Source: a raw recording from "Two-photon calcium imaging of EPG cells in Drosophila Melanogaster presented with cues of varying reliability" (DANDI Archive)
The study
The authors image EPG neurons, the head-direction (compass) cells of the Drosophila central complex, in head-fixed flies walking on an air-supported ball, and ask how the reliability of visual and wind cues shapes the head-direction signal and how cues are combined and learned.

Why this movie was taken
It is one of many recordings across flies and cue conditions, not chosen for what it shows. Adult female fly 64 (60D05/GCaMP7f) sees a bright stripe rotating in open loop, independent of her turns; its speed, direction and position are not in the file. GCaMP7f brightens with calcium, a proxy for activity. The protocerebral bridge, a row of glomeruli in which each half maps the full circle of directions, runs across the frame. Top: two-photon fluorescence, mean of 12 planes. Bottom: rise above each pixel's 20th percentile; leftover brain movement also shows. 138 frames, 0 to 29.88 s, each averaging two volumes; rotated, smoothed, motion-corrected in plane, possibly mirrored; no scale. Cumulative heading: 0 to about -50 degrees by 5 s, steady to 12 s, about -106 by 15 s, brief change near 16 s, then nearly constant to 27 s, where the listing ends.

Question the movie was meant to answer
How, if at all, does EPG activity across the bridge change over time while the stripe rotates independently of the fly's turns?

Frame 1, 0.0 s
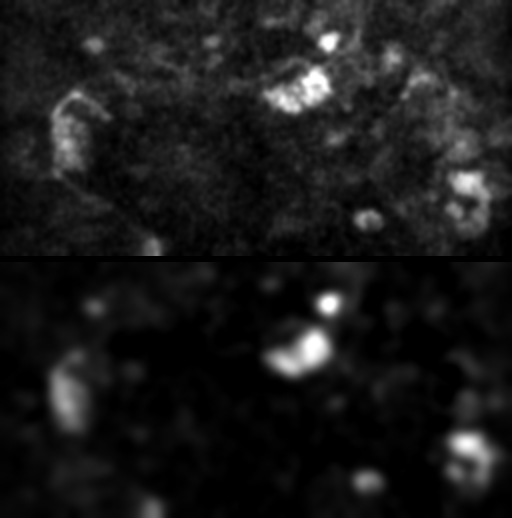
EPG neurons form the fly's compass. From other work, each has dendrites in a wedge of the ring-shaped ellipsoid body and sends an axon to one bridge glomerulus. Local excitation, partly through loops with PEN neurons, and broad inhibition, including from Delta7 cells, sustain one bump of activity. Self-motion input shifts the bump as the fly turns, while inhibitory ring neurons carrying visual input anchor it to cues through plastic synapses. Because each bridge half maps the whole circle, one heading should appear as two patches, one per half [PMC9477501]. Here the stripe rotates regardless of her turns, setting visual drive against self-motion.

At the start, EPG activity is already gathered into one patch per half. GCaMP7f is strongest in two neighbouring inner glomeruli of one half, a little out from the midline, and weaker in the outermost glomeruli of the other, with the rest of the bridge nearly silent. The two patches lie about eight glomeruli apart, half the bridge, as expected of one heading. That heading is close to the map's wrap point, where inner and outer glomeruli represent neighbouring directions. The compact spots off the bridge, one with a dark centre below the brighter half's quiet outer end and one joined to the other outer end by a fine process, are probably cell bodies. One frame cannot show whether stripe or self-motion set this position.

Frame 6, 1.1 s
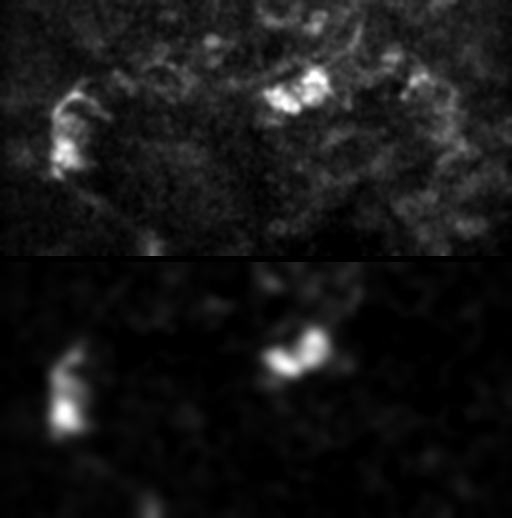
The compass bump edges along the ring by about 15 degrees, a small shift rather than a jump. From 0.2 s, EPG activity in the brighter half falls in the outer of its two active glomeruli by about a quarter, holds in the inner one and begins to appear in the glomerulus next to the midline. In the opposite half, the outermost glomerulus roughly doubles by 0.9 s while its neighbour holds. One patch moves inward and the other outward, so both shift in the same direction along the bridge, as expected of one heading. She turns about 21 degrees in this first second, so self-motion could supply all of the shift, but the stripe's motion is unknown and its pull cannot be separated.

Several off-bridge cell bodies vanish together by 0.2 s, too abruptly and jointly for calcium decay, so a depth shift probably affected the first frame.

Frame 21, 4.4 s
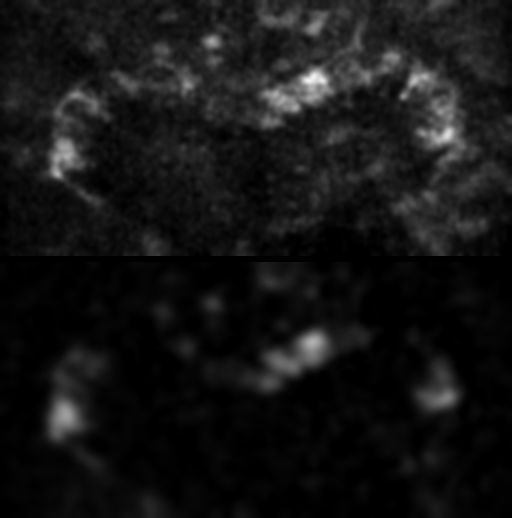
The compass bump edges on, leans back, then loses its sharp peak and spreads. Until about 2.5 s, EPG activity in the brighter half keeps passing inward, the inner of its two main glomeruli dominating as the outer one dims, and the opposite outermost glomerulus stays bright. By 3.3 s the outer one has recovered and leads again while the opposite outer end weakens, a small step back in both halves. From about 3.5 s to 4.4 s, GCaMP7f falls in all these old glomeruli, while the brighter half's own outer end, the next direction across the wrap, lights up and strengthens. Fainter activity also appears behind the bump, on its trailing side in both halves.

Spread both ahead and behind is not a simple rotation, although the new patch across the wrap could be the start of a crossing. She turns only about 15 degrees over this interval. Conflict between stripe and self-motion, or less excitatory drive to the ring, could flatten the bump. Some off-bridge spots also fade or appear, so a depth shift may contribute.

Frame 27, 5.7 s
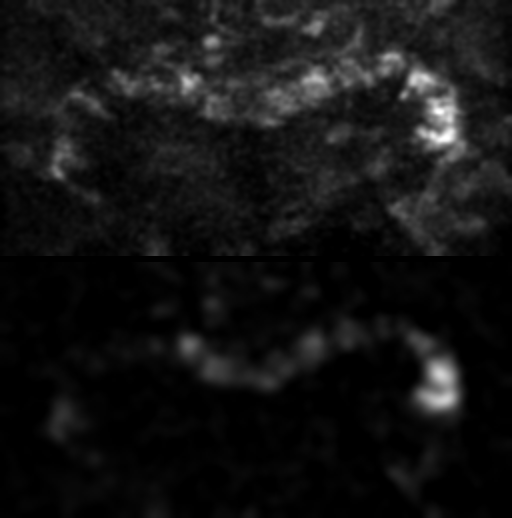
The compass bump now shifts across the map's wrap point, more as a handover than a glide. In the brighter half, EPG activity drains from the inner glomeruli while GCaMP7f climbs at the outer end and extends inward. In the opposite half, the outer end fades and two inner glomeruli gain signal. A single bump moving the same way through both wrapped maps predicts exactly this pairing, though the second half's new patch is much weaker.

The shift is uneven. At 4.6 to 4.8 s activity briefly spreads outward, on the trailing side of the old inner patch, then retracts, and the bump is at its flattest. The clearest transfer comes after 5.2 s, about 60 degrees in half a second. The old patch shrinks in place as the new one grows, without the glomeruli between them peaking in passing, so competition probably switches the winner. Her heading is nearly steady from about 5 s, so the moving stripe, acting through inhibitory visual ring neurons, is a likely driver, although delayed calcium signal from her earlier turn could contribute. A depth shift explains these opposite, paired changes poorly.

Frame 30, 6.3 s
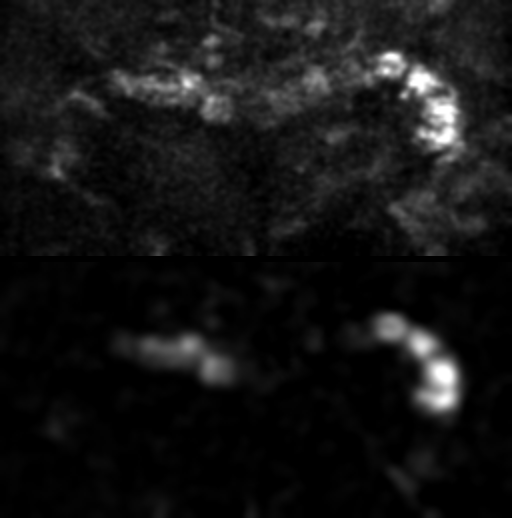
The compass bump completes its passage across the wrap point and consolidates into one matched patch per bridge half. In the stronger half, EPG activity spreads inward from the outer end to about four neighbouring glomeruli, while the remaining inner signal is nearly gone by 6.1 s. In the opposite half, the outer end fades and the patch beside the midline strengthens and extends outward, most clearly by 6.3 s. Both halves therefore shift in the same direction along the bridge, as expected for a single moving heading.

Neurons ahead of the bump are probably recruited by local excitation, while broad inhibition, probably including Delta7 cells, silences those behind. Slow calcium decay may make the trailing side look wider than the spiking. New glomeruli are still brightening a second after her heading steadied, which weakens delayed signal from her turn and favours the stripe as driver. The second half remains dimmer, perhaps from unequal expression or sampling.

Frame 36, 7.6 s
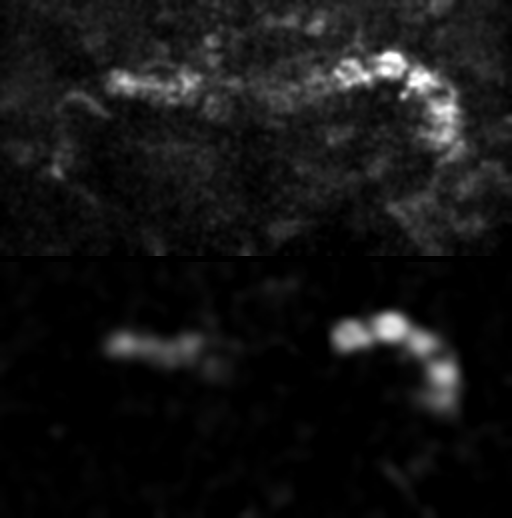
The compass bump slips back briefly, then steps onward in the same direction. From 6.3 to 6.8 s, EPG activity holds or creeps forward in both bridge halves. At 7.0 to 7.2 s the leading glomerulus of the stronger half loses more than half its signal and the opposite half's leading edge dims too, a retreat of about 30 degrees. At the same time faint GCaMP7f returns to the stronger half's inner glomeruli and the opposite outer end, where the bump sat before crossing. From 7.2 s the next inner glomerulus brightens, and by 7.6 s it and its recovered outer neighbour lead while the outermost glomeruli dim. In the opposite half, the patch beside the midline fades as the outer edge of its active stretch strengthens, giving the matched shift expected of one heading.

Her heading is steady throughout, so self-motion is an unlikely driver and the rotating stripe a likely one, though its motion is unknown. The brief spread recalls the broadening before the earlier shift. Perhaps inhibition weakens momentarily, letting EPG neurons at the old site respond again, then competition restores one peak. The outer glomeruli's lingering signal may partly reflect slow calcium decay.

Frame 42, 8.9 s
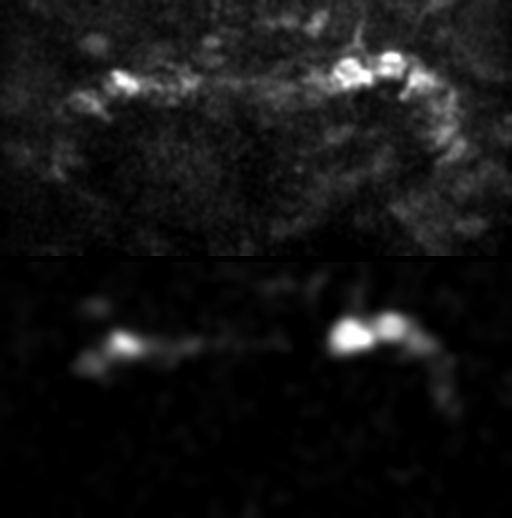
The compass bump keeps moving in the same direction and narrows as it goes. In the stronger half, the peak passes from one glomerulus to its inner neighbour around 8 s, while the outer glomeruli fade progressively, so activity spread over about five becomes concentrated mainly in two. In the opposite half, EPG activity drains from the inner stretch, sharpens at its outer edge and recruits the next glomerulus outward from 8.5 s. That is again a matched shift of one heading.

The handover is gradual, and no inward spread precedes it, weakening my suggestion that broadening sets up each step. With her heading still steady, the stripe remains the likelier driver. Growing activity at the leading edge probably recruits inhibition that silences the trailing EPGs, though calcium decay sets how fast their signal fades.

The new outer patch appears as a nearby thin process changes shape and an off-bridge spot brightens, so a depth shift may exaggerate it; the spot could also be an active cell body.

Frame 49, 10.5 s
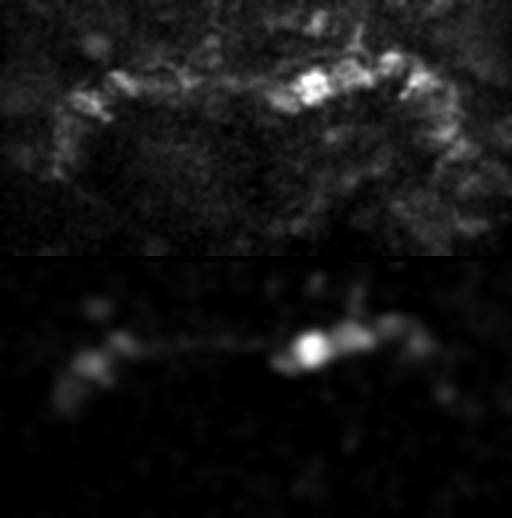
The compass bump stalls, leans slightly backward, then steps quickly onward in its established direction. Until 9.6 s the same two glomeruli dominate the stronger half, and their outer neighbours regain some GCaMP7f, as does the inner stretch of the opposite half. By 10.0 s the next inner glomerulus is recruited; by 10.5 s it is the clear peak, with its inner neighbour joining. In the opposite half the old peak fades while the next outer glomeruli strengthen, keeping the two maps matched.

The former peak dims sharply within about half a second, so those EPG neurons probably lost drive abruptly, with inhibition helping. Her heading is steady, so the stripe remains the likely driver. Its movement may itself be uneven, or local excitation may hold the bump until visual drive tips it onward.

The opposite half's outer patch keeps growing while the nearby off-bridge spot changes little, which weakens my depth-shift explanation for it.

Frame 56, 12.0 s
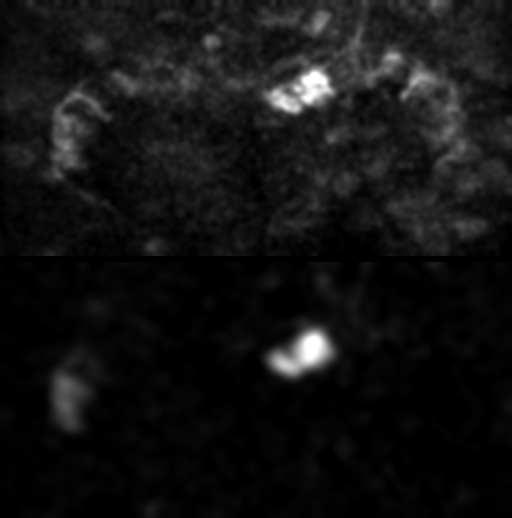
The compass bump sheds its trailing side and leans into the next direction while its peak stays put. In the stronger half, the glomeruli behind the peak fade almost to baseline by about 11.3 s, while the inner neighbour strengthens until about 11.8 s and then levels off, leaving two active glomeruli. In the opposite half, GCaMP7f drains from the inner stretch and gathers toward the outer end, the matched shift expected of one heading.

The trailing EPG neurons have probably lost drive and been inhibited; their fade over most of a second may largely be calcium clearing after spiking fell. The narrow bump suggests strong competition, with little sign now of conflicting drive.

Activity is nearing the wrap point it crossed at about 5 to 6 s, so the bump has travelled most of the way around the compass while her heading barely changed. That strongly favours the rotating stripe over self-motion, although spontaneous drift cannot be excluded without its trajectory.

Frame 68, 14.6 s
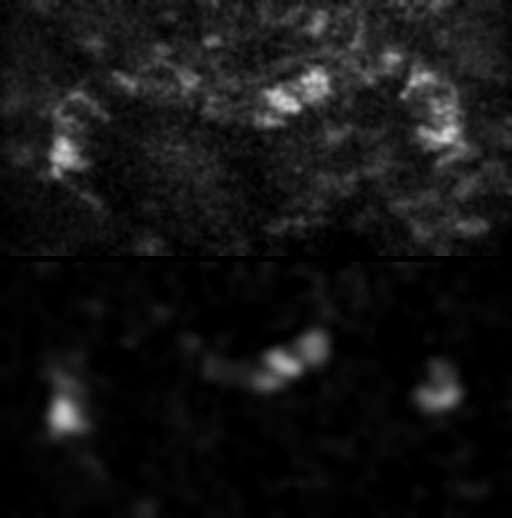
The compass bump reaches the wrap point again and begins to cross it, so EPG activity has gone roughly once around the compass since the first crossing about ten seconds ago. In the stronger half, the inner of the two active glomeruli becomes the peak by 12.9 s, while its outer neighbour declines and weaker signal appears further inward. In the opposite half, activity condenses at the outermost end by about 13.3 s. The outer end of the stronger half then starts to light at 14.2 s and is clear by 14.6 s, as faint signal appears just across the midline, the matched wrap expected of one heading.

The peak dims as activity spreads, recalling the broadening at 4.4 s. Probably EPG neurons on both sides of the wrap now share the drive, which supports reading that broadening as the start of a crossing rather than conflict.

She turns by about 50 degrees between 12 and 15 s, yet the turn does not visibly push the bump along. During her fastest second, about 40 degrees between 13 and 14 s, the bump moves less than 10 degrees, and its pace over the whole interval is slower than while she stood still. Self-motion could still oppose the stripe here, or act with a delay.

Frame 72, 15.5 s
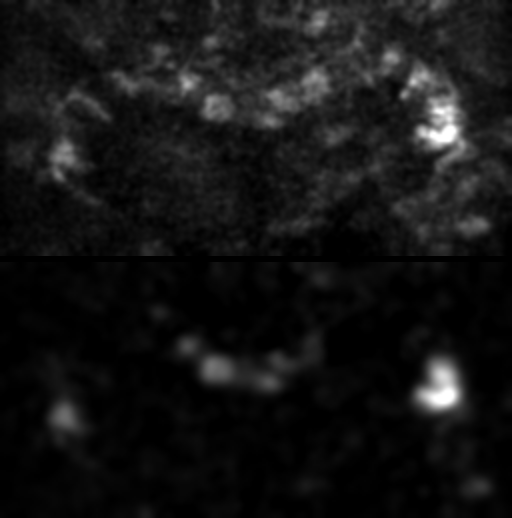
The compass bump carries through the wrap point and sharpens on the far side, repeating the crossing at about 5 to 6 s. In the stronger half, EPG activity drains steadily from the inner glomeruli while the outer end doubles in brightness and extends inward, becoming the bridge's strongest signal. In the opposite half, the outer end fades by about half as a glomerulus a little out from the midline emerges, clearest at 15.5 s, with a weaker one beyond it. These opposed, paired changes fit one heading shifting the same way through both maps, and a depth shift explains them poorly.

The dimming at 14.6 s was therefore probably drive shared across the wrap. Local excitation now probably builds the new peak while inhibition, with slow calcium clearance, shuts down the old one.

A similar crossing after roughly ten seconds suggests a repeating external drive, most likely the stripe. Her recent turn may still contribute.

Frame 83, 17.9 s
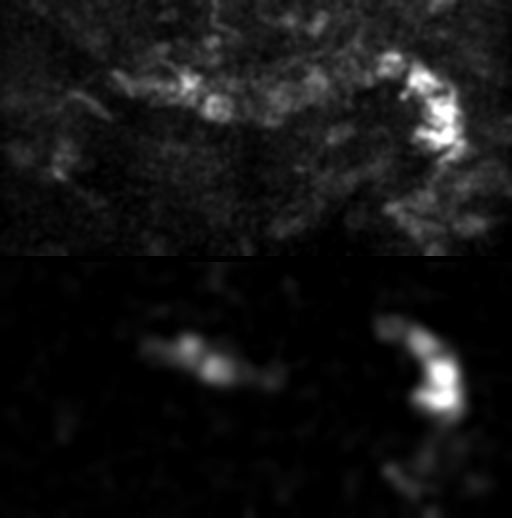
The compass bump finishes its second wrap crossing, more slowly than the first, and again settles as one matched patch per half. In the stronger half, EPG activity reaches the next inner glomerulus by 15.9 s, makes little net progress until about 17.0 s, then extends until roughly four neighbours are active; the brightest signal is still at the outer end. The leftover activity near the midline in this half fades. In the opposite half, the outer end is almost silent by 17.9 s, while the active stretch beside the midline extends outward.

The old and new sides coexisted for over two seconds, longer than calcium decay alone readily explains, so the old EPG neurons probably kept some drive until inhibition prevailed. The brief heading change near 16 s might have slowed the handover. The later advance comes while she barely turns, favouring the stripe. Processes below the outer end also brighten, so a small depth shift may contribute.

Although this crossing is slower, the bump reaches the far side about 12 s after it did so near 6 s, so a regularly repeating drive remains plausible.

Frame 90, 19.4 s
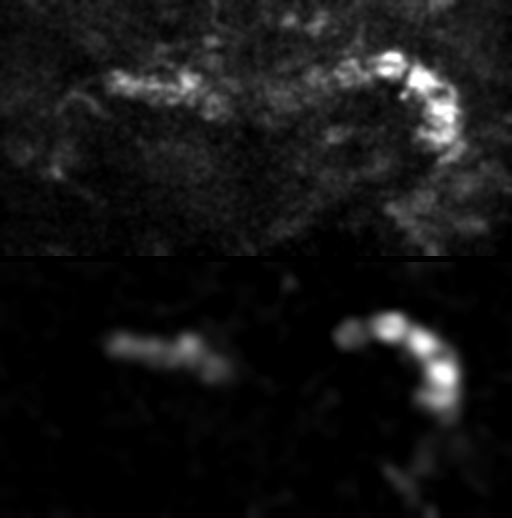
The compass bump advances again in its established direction after a brief slip back, adding glomeruli in front faster than it releases those behind. In the stronger half, the next inner glomerulus brightens to 18.5 s, loses about a third of its signal by 19.0 s, then recovers as a further one appears faintly. By 19.4 s both have strengthened as the outermost glomeruli dim, leaving about five neighbours active. In the opposite half, the leading edge also dims and recovers, and the glomerulus nearest the midline then fades as GCaMP7f extends outward, the matched shift of one heading.

Recruitment runs only through immediate neighbours, so local excitation combined with displaced visual drive probably moves the bump. A similar but larger slip came at about 7.0 s, just after the first crossing, so EPG neurons may be harder to recruit at this part of the ring, or the stripe's drive may weaken there. Inhibition and slow calcium clearance lag behind, which may explain the broad profile, as at 7.6 s. She barely turns, so the stripe remains the likelier driver.

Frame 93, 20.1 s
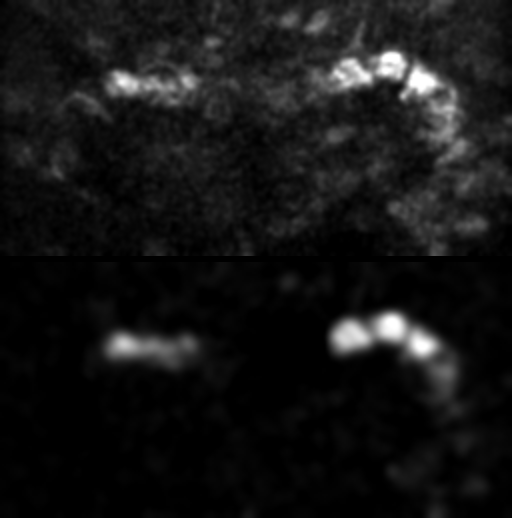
The compass bump now releases its trailing side and moves onward in the established direction. In the stronger half, the two outermost active glomeruli dim sharply between 19.4 and 19.6 s and are weak by 20.1 s, while the leading inner glomerulus gains most after 19.6 s, nearly matching its two bright outer neighbours. In the opposite half, the glomerulus nearest the midline goes almost silent as EPG activity concentrates at the outer edge, keeping the two maps matched.

The rear's steepest fall precedes the front's main rise, so the trailing EPG neurons probably lost drive early, through displaced visual input or inhibition recruited by the growing front. Her nearly constant heading still favours the stripe.

The trailing signal fell by more than half within about 0.4 s, so calcium can clear quickly here. That weakens my suggestion that slow clearance broadened the bump at 19.4 s; those neurons were probably still firing.

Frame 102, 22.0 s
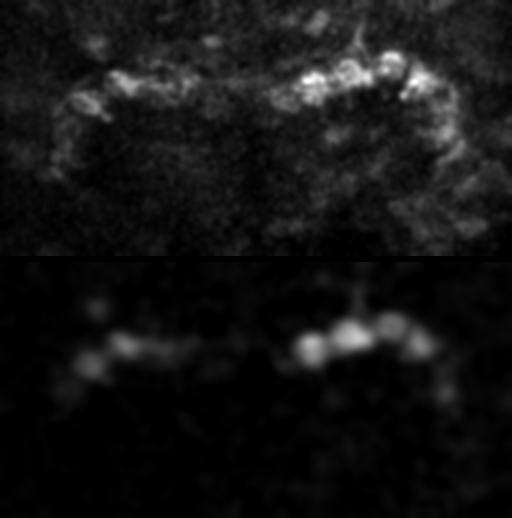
The compass bump holds for over a second, then jumps onward in its established direction. In the stronger half, the leading glomerulus becomes the peak by 20.5 s, and three neighbours then keep their pattern until about 21.4 s. A further inner glomerulus is faint at 21.8 s and strong by 22.0 s, just as the two behind the peak dim sharply. The opposite half shifts with it: GCaMP7f fades nearest the midline while the next outer glomerulus, weak from 20.5 s, strengthens.

The new front probably grows by local excitation and recruits inhibition, spreading activity over four dimmer glomeruli. With her heading steady, the stripe remains the likelier driver. A stall and quick step also occurred near 9 to 10.5 s, apparently in much the same region, so some ring positions may hold the bump longer, or the stripe may move unevenly.

An off-bridge spot near the dimmer half appears with the new outer signal, as it did around 8.9 s. This recurrence favours an active cell body, although a depth shift remains possible.

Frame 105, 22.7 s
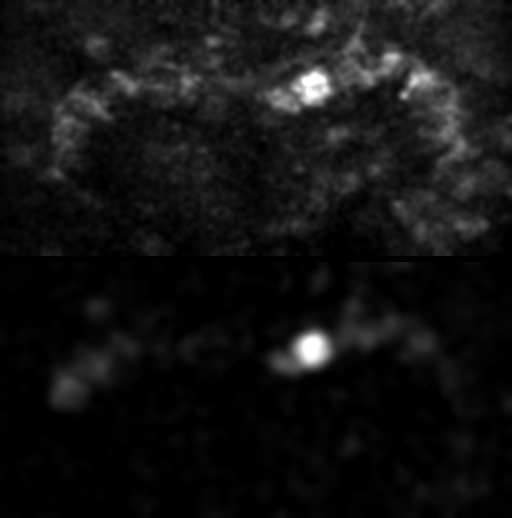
The compass bump resolves its spread into one sharp peak at the new heading. In the stronger half, the glomerulus that joined at 22.0 s is already the peak by 22.2 s and brightens further by 22.5 s. The three behind it fade progressively to weak signal by 22.7 s, while the next inner neighbour begins to rise. In the opposite half, EPG activity drains from the inner stretch and shifts to the outer end, the matched direction for one heading.

The gain in one glomerulus alongside loss in its neighbours looks like competition: local excitation probably builds the winner, and the inhibition it recruits silences the rest. Displaced visual drive probably tips the contest, since her heading is steady. The broad profile at 22.0 s was therefore a brief handover.

The opposite half's new patch stays dim and broad rather than sharpening equally, so unequal expression or poor sampling of its outer end probably hides part of the match.

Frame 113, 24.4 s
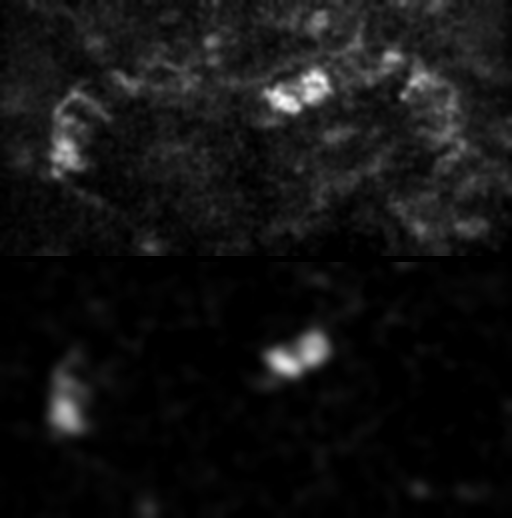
The compass bump advances by a gradual handover between two neighbouring glomeruli and again nears the wrap point. In the stronger half, the inner neighbour brightens steadily from 22.7 s while the old peak stays strong until about 23.8 s. The old peak then dims, leaving the inner one dominant by 24.2 s, and the weak trailing activity is essentially gone by 23.3 s. In the opposite half, EPG activity drains from the inner stretch and condenses at the outer end, clearest at 24.4 s, matching the same heading shift.

Local excitation probably lets both neighbours fire together until displaced visual drive and inhibition favour the leading one. Her heading is nearly constant, so the stripe remains the likely driver. The same handover occurred by 12.9 s, so this lap took between 11 and 12 s, giving further support to a recurring drive.

The opposite outer patch now sharpens in the outermost glomerulus, while the two just inside it stayed dim as the bump passed, as they did near 11 s. A recurring dim spot in one place favours unequal expression or sampling of those glomeruli over a change in EPG activity.

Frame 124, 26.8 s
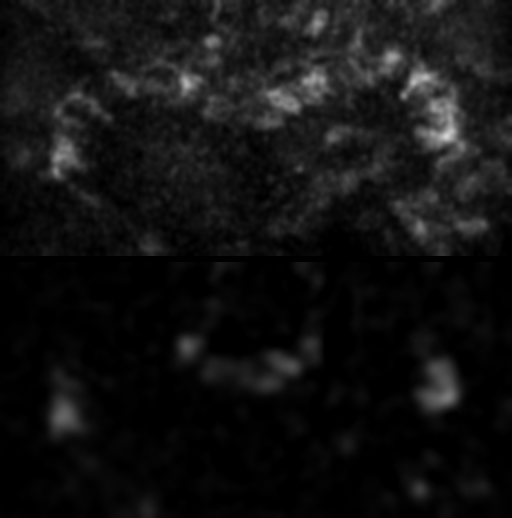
The compass bump holds at the wrap point for nearly two seconds, then begins its third crossing. Until 26.0 s, EPG activity stays in the same places. In the stronger half, the outer of the two bright glomeruli dims early and then holds, while the next inner neighbour strengthens modestly; the opposite outer end remains strong. By 26.4 s, GCaMP7f appears faintly at the stronger half's outer end and in an opposite glomerulus a little out from the midline. Both are clear by 26.8 s, as the old patches in each half fade and weak signal bridges the midline. This is again one heading wrapping in the same direction through both maps.

Drive is probably shared across the wrap, leaving a broad, dim profile until competition selects the new side. The previous crossing began about 12 s ago, alongside a turn. This one starts while her heading is nearly constant, so a turn is not required, which favours the stripe. The pause may reflect uneven stripe motion or local excitation holding the bump.

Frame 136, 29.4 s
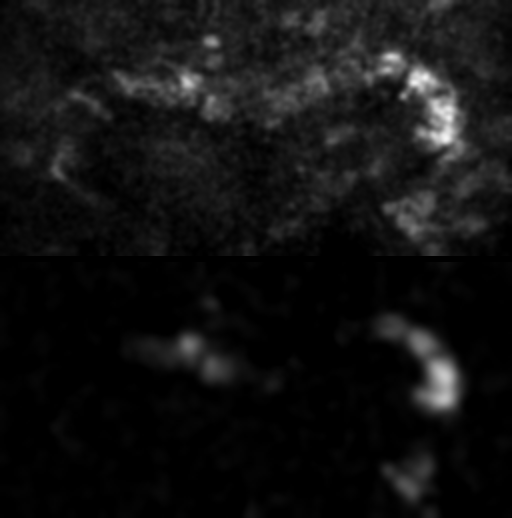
The compass bump completes its third wrap crossing in the same direction, settling again as one matched patch per half. In the stronger half, EPG activity builds first in the outermost glomeruli. Weak inward extensions come and go until about 29.0 s, then by 29.4 s roughly four neighbours are active. The inner glomeruli fade unevenly, with a partial rebound at 28.6 s. In the opposite half, the outer end dims steadily to near silence while the glomerulus beside the midline strengthens and activity begins to extend outward.

Old and new sides again overlap for over two seconds, so the old EPG neurons probably kept some drive until inhibition prevailed. The second crossing's slowness therefore need not reflect the heading change near 16 s, though her heading is unlisted after 27 s, so a turn cannot be excluded here.

Processes below the outer end brighten from 28.1 s, as in the second crossing. This recurrence favours calcium activity in EPG neurites or cell bodies, though a depth shift remains possible.

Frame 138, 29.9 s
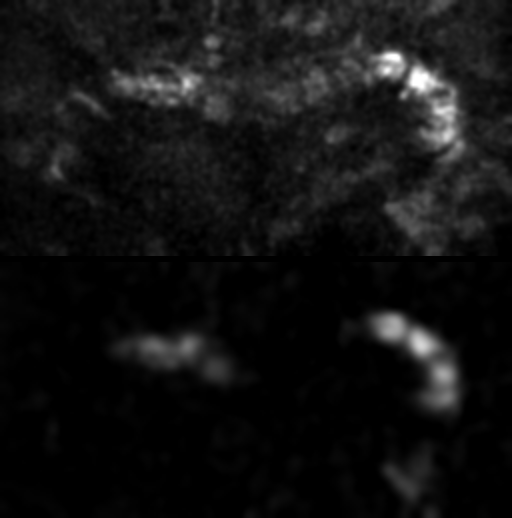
The compass bump moves promptly off the wrap point, shifting its peak inward while staying about four glomeruli wide. In the stronger half, the two leading inner glomeruli brighten through 29.7 s and the outermost ones dim, so by 29.9 s the second from the front is the peak. In the opposite half, GCaMP7f fades beside the midline and strengthens outward, the matched shift. Front and rear change together, consistent with local excitation recruiting new EPG neurons as inhibition removes old ones.

The processes below the outer end dim along with the outermost glomeruli, further favouring EPG activity over a depth shift there. This half-second shift took about two seconds after the second crossing, so ring position alone does not set the pace.

Across the movie, one bump circles the compass about two and a half times, unevenly in detail but in one net direction and at a steady average of about one lap per 12 s, mostly while her listed heading is steady. The rotating stripe probably drives it, though without its trajectory, and with her heading unlisted here, that remains inference.

